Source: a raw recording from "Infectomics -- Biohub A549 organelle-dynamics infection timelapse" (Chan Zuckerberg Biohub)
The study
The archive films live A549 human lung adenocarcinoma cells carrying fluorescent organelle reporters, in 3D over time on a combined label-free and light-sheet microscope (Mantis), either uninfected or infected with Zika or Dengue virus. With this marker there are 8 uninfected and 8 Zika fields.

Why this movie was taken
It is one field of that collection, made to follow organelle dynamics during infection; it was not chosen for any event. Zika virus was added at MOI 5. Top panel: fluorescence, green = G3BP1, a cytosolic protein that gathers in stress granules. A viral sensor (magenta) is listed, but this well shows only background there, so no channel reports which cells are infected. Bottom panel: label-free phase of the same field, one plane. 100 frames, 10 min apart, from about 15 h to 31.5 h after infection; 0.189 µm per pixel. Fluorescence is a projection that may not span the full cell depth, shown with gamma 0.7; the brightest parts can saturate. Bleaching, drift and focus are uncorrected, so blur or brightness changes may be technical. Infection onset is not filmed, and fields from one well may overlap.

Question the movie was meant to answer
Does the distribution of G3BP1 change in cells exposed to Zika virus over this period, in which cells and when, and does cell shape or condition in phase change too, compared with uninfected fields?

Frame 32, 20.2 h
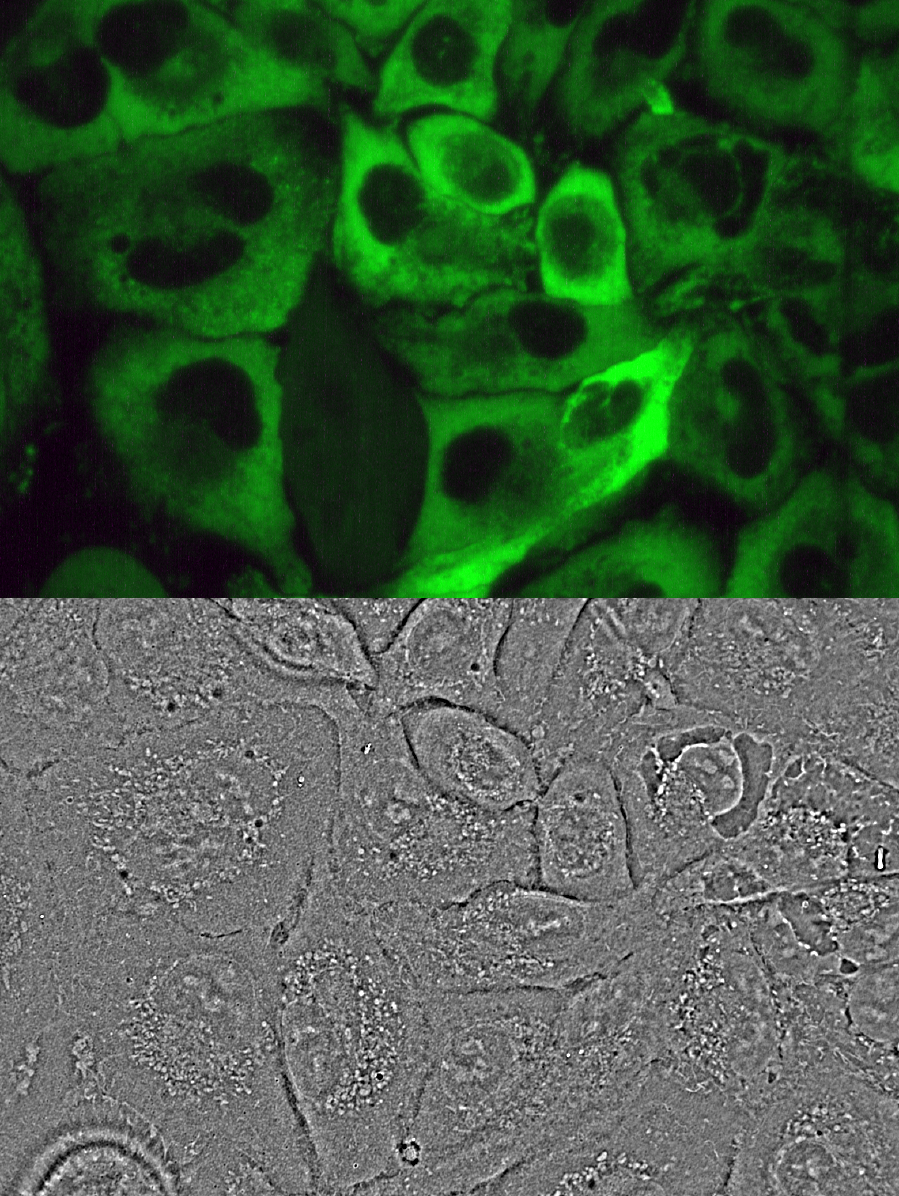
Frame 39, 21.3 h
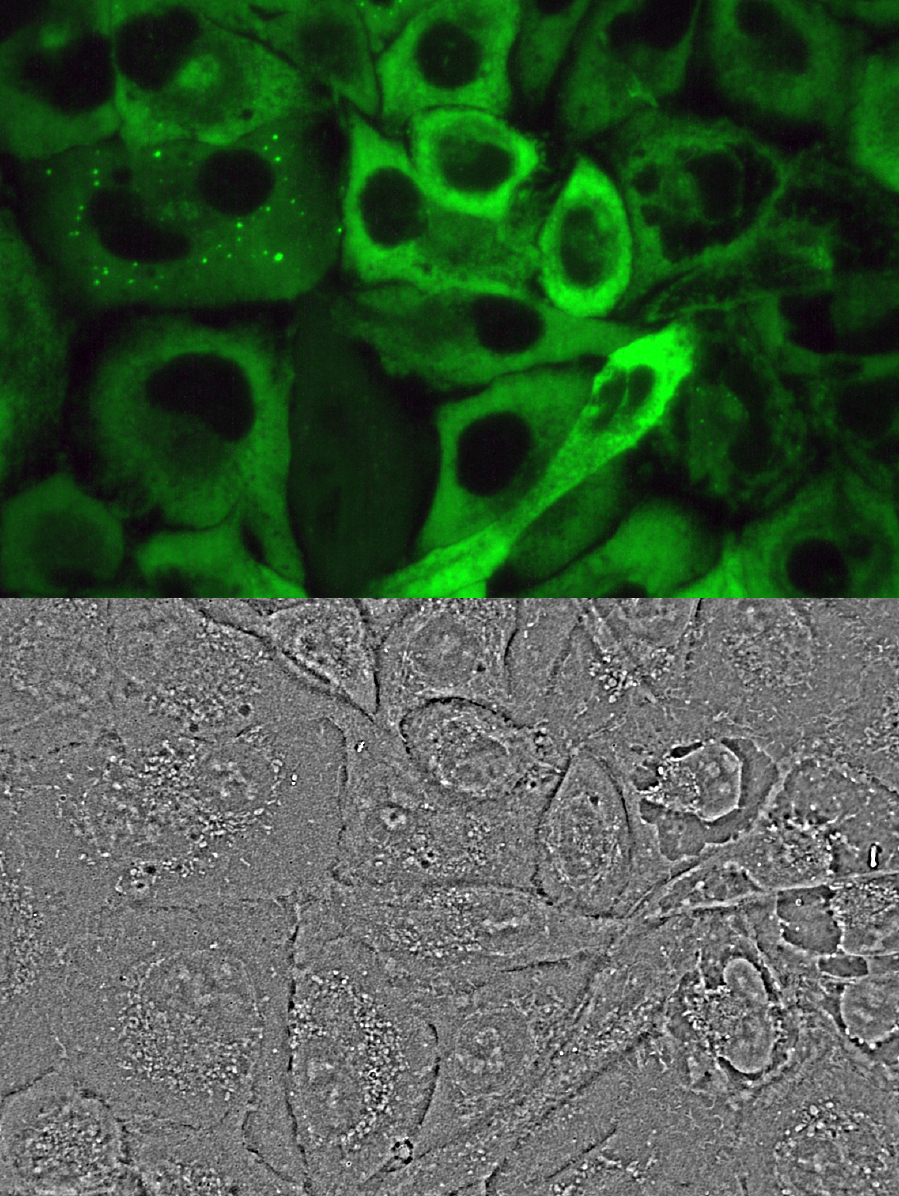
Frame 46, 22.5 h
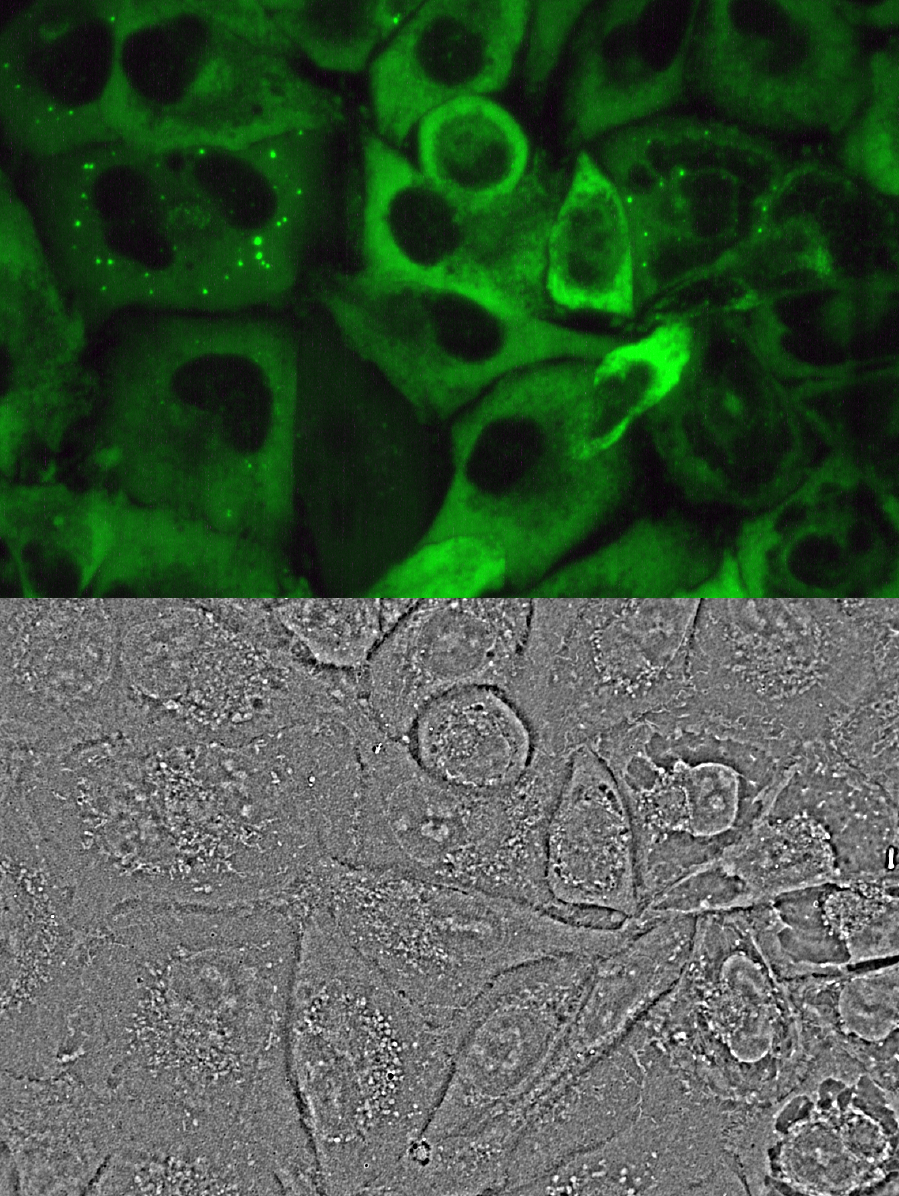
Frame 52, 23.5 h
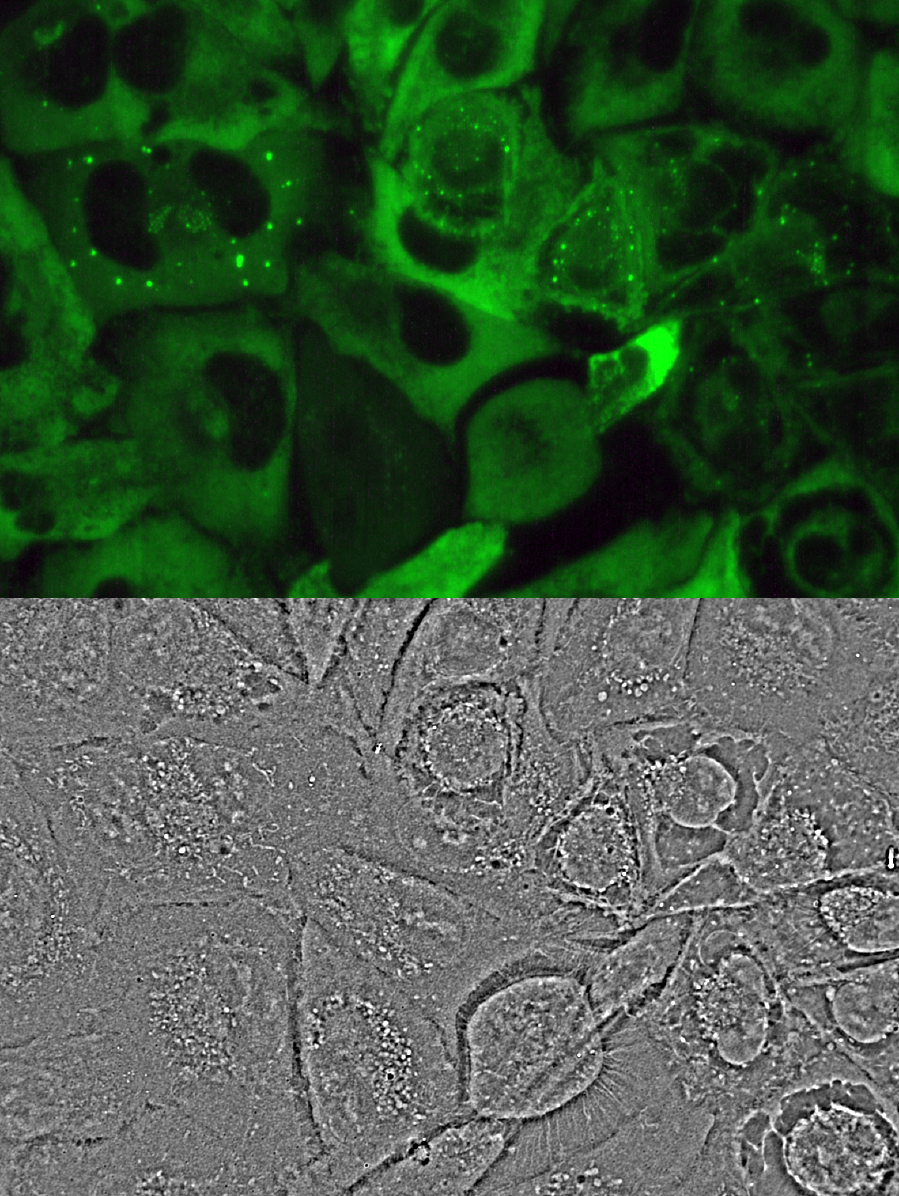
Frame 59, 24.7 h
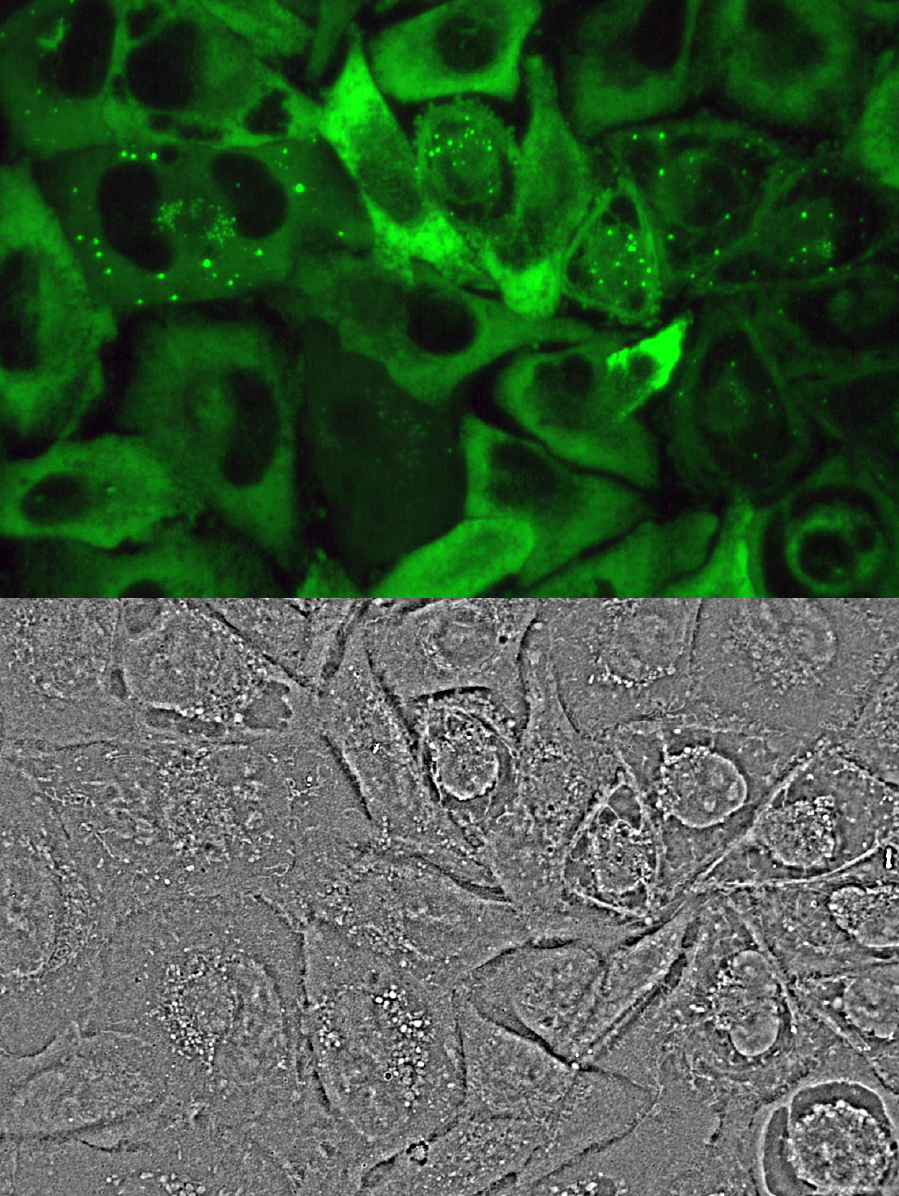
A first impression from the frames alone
Sister cells run through vacuolation, granules and collapse nearly in step, while a later sister pair both stay healthy. Seen: the daughters separated at 19.5 h both mottle at 22.7-23.0 h, form puncta at 23.2 and 23.3 h, and collapse at about 25.3 and 26.0 h. The pair born near 24.3 h both keep diffuse G3BP1 and stay spread to 31.5 h. Inference: the timer or the susceptibility may be set before division by inherited viral load, reporter level or stress state. Two pairs cannot exclude chance or shared neighbourhood.

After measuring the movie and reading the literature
Sister cells often respond together, not always
In Zika-exposed cultures, two of seven filmed pairs of newly divided sister cells filled with vacuoles, formed stress-granule-like dots and collapsed within about an hour of each other at each step, but three of the seven differed by hours or in fate, and unrelated cells can also respond together.

The tests that would decide this first: a comparison of sisters with matched neighbours was not run, because too few pairs exist, and a crude count does not favour sisters: granule onset agrees within one frame in 2 of 6 sister pairs and in 3 of 6 pairings of four unrelated cells. Well B2 has no infection readout, so any role of viral load is untested.

When a cell divides, its daughters receive much the same cytoplasm and may react alike to stress. The first reader saw this in a Zika-exposed field, and the pixels bear it out. A bright cell divides at frame 28. About three hours later both daughters fill with vacuoles within a frame of each other, in fluorescence and in phase. G3BP1 puncta appear in the upper daughter at frame 50 and the lower at 51; tracked spot counts jump from 5 to 34 and from 10 to 26. The upper has collapsed by frame 64, the lower by 68. A pair born at frame 55 keeps diffuse G3BP1 and a spread shape for 7.5 h. Drift is small and no frames repeat. Projection and focus could move an onset by about a frame but would not readily make persistent vacuoles in both channels.

I scored seven Zika sister pairs. The whole sequence runs nearly in step in two: the main pair and one in C2_000001, another well, where both daughters vacuolate at frames 19-20, form puncta about 2-4 frames apart and shrink between 70 and 72. Three disagree. In C2_000001 one pair forms puncta together at frame 12, but one daughter collapses by 24 while the other lives to 100; another is about 15 frames apart, and its earlier daughter clears its granules. In B2_000000 a pair is about 9 frames apart. In C2_000000 a pair forms puncta together, but so does a neighbour. Two control pairs stay free of vacuoles and puncta.

Unrelated cells also coincide: two in the main field form granules in frame 42, as does a cell in another field of that well, hinting at a shared trigger. In favour of kinship, both main sisters pass from vacuoles to granules in 3-4 frames and the one adjacent unrelated cell took about 16-20.

I favour ordinary sister resemblance (about 50%, inferred) over a shared local or well-wide trigger (about 35%). A strict timer or fate fixed before division is contradicted by three of seven pairs. Some apparent sisters re-merge and would mimic synchrony. The closest paper opened, PMC6039982, shows A549 sisters sharing vacuoles and death modality under a toxin; only the viral, G3BP1 setting is new.

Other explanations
(1) Shared neighbourhood or a well-wide trigger, no lineage effect (about 35%). For: unrelated main-field cells form granules in f42; a cell in another field of the same well (B2_000000, lower daughter of the top pair) also does so in f42; in C2_000000 a neighbour of pair B does so at f37 with both sisters; crude unrelated agreement 3 of 6. Against: cells touching main pair 1 stay diffuse when it responds at f50-51, and the adjacent vacuolated cell ran on another schedule (n=1).
(2) Virus load or susceptibility fixed before division (first reader's preferred reading; about 10%). For: main pairs 1 and 2 are alike within and unlike between pairs (n=2, with different birth times and places). Against: 3 of 7 pairs discordant. Infection state unknown, so untested.
(3) Sisters still joined, so not independent (about 5% for main pair 1). For: two apparent sister pairs re-merged into one binucleate cell (C2_000000, split f8, one cell by f19; apparently B2_000000, split f26, two nuclei in one cell by f60); the C2_000000 B boundary is unclear. Against: main pair 1 lie apart from f32 and collapse separately.
(4) Imaging artefact: unlikely. The fluorescence projection may miss part of the depth and focus varies, so onset could shift by about a frame, and granules in bright cytoplasm could be hidden; this weakens one-frame claims. It cannot readily make vacuoles that appear in separately acquired phase and persist, or cell collapse. Sensor bleed-through into green in C2 was not tested.

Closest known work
PMC6039982 (opened, passages read; the only paper opened): A549 cells under a marine toxin; sister cells tend to die by similar modality, and a figure described in the text shows sisters sharing vacuoles apparently passed from the mother. Same: cell line, sister resemblance in vacuoles and death. Differs: toxin not virus, no G3BP1; here vacuoles arise about 3 h after division in main pair 1. Left as new: only the setting (Zika-exposed, G3BP1 puncta) and one pair with joint granule onset but opposite fates.
Not opened, abstract openings only: PMC6303304, sister-cell correlations of division and apoptosis under drug; PMC6418128, correlated, synchronous transcription in sister stem cells; PMC9555206 and PMC7697661, Zika-induced vacuoles and death in neural progenitors, no lineage in the openings; PMC5850402, live reporter of Zika infection, no sister analysis in the opening.

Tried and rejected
Whole-field spot counts as a puncta measure: rejected, as the uninfected field also gives 135-343 detections per frame after f1. Sensor translocation as infection readout in C2: not used, since nuclei are magenta broadly and no sensor-bearing uninfected well was offered. Main bottom-left pair (split about f34): at frame edge, not scorable. Main top-right mitosis (f10-12): one daughter clearly visible, diffuse to f100. B2_000000 lower pair (f50-52): not scored to the end. Re-merged pairs excluded; including them would inflate synchrony. Two touching vacuolated cells in B2_001000: birth not filmed. No statistical test; sister and unrelated onsets were scored by eye and from different sets of fields.

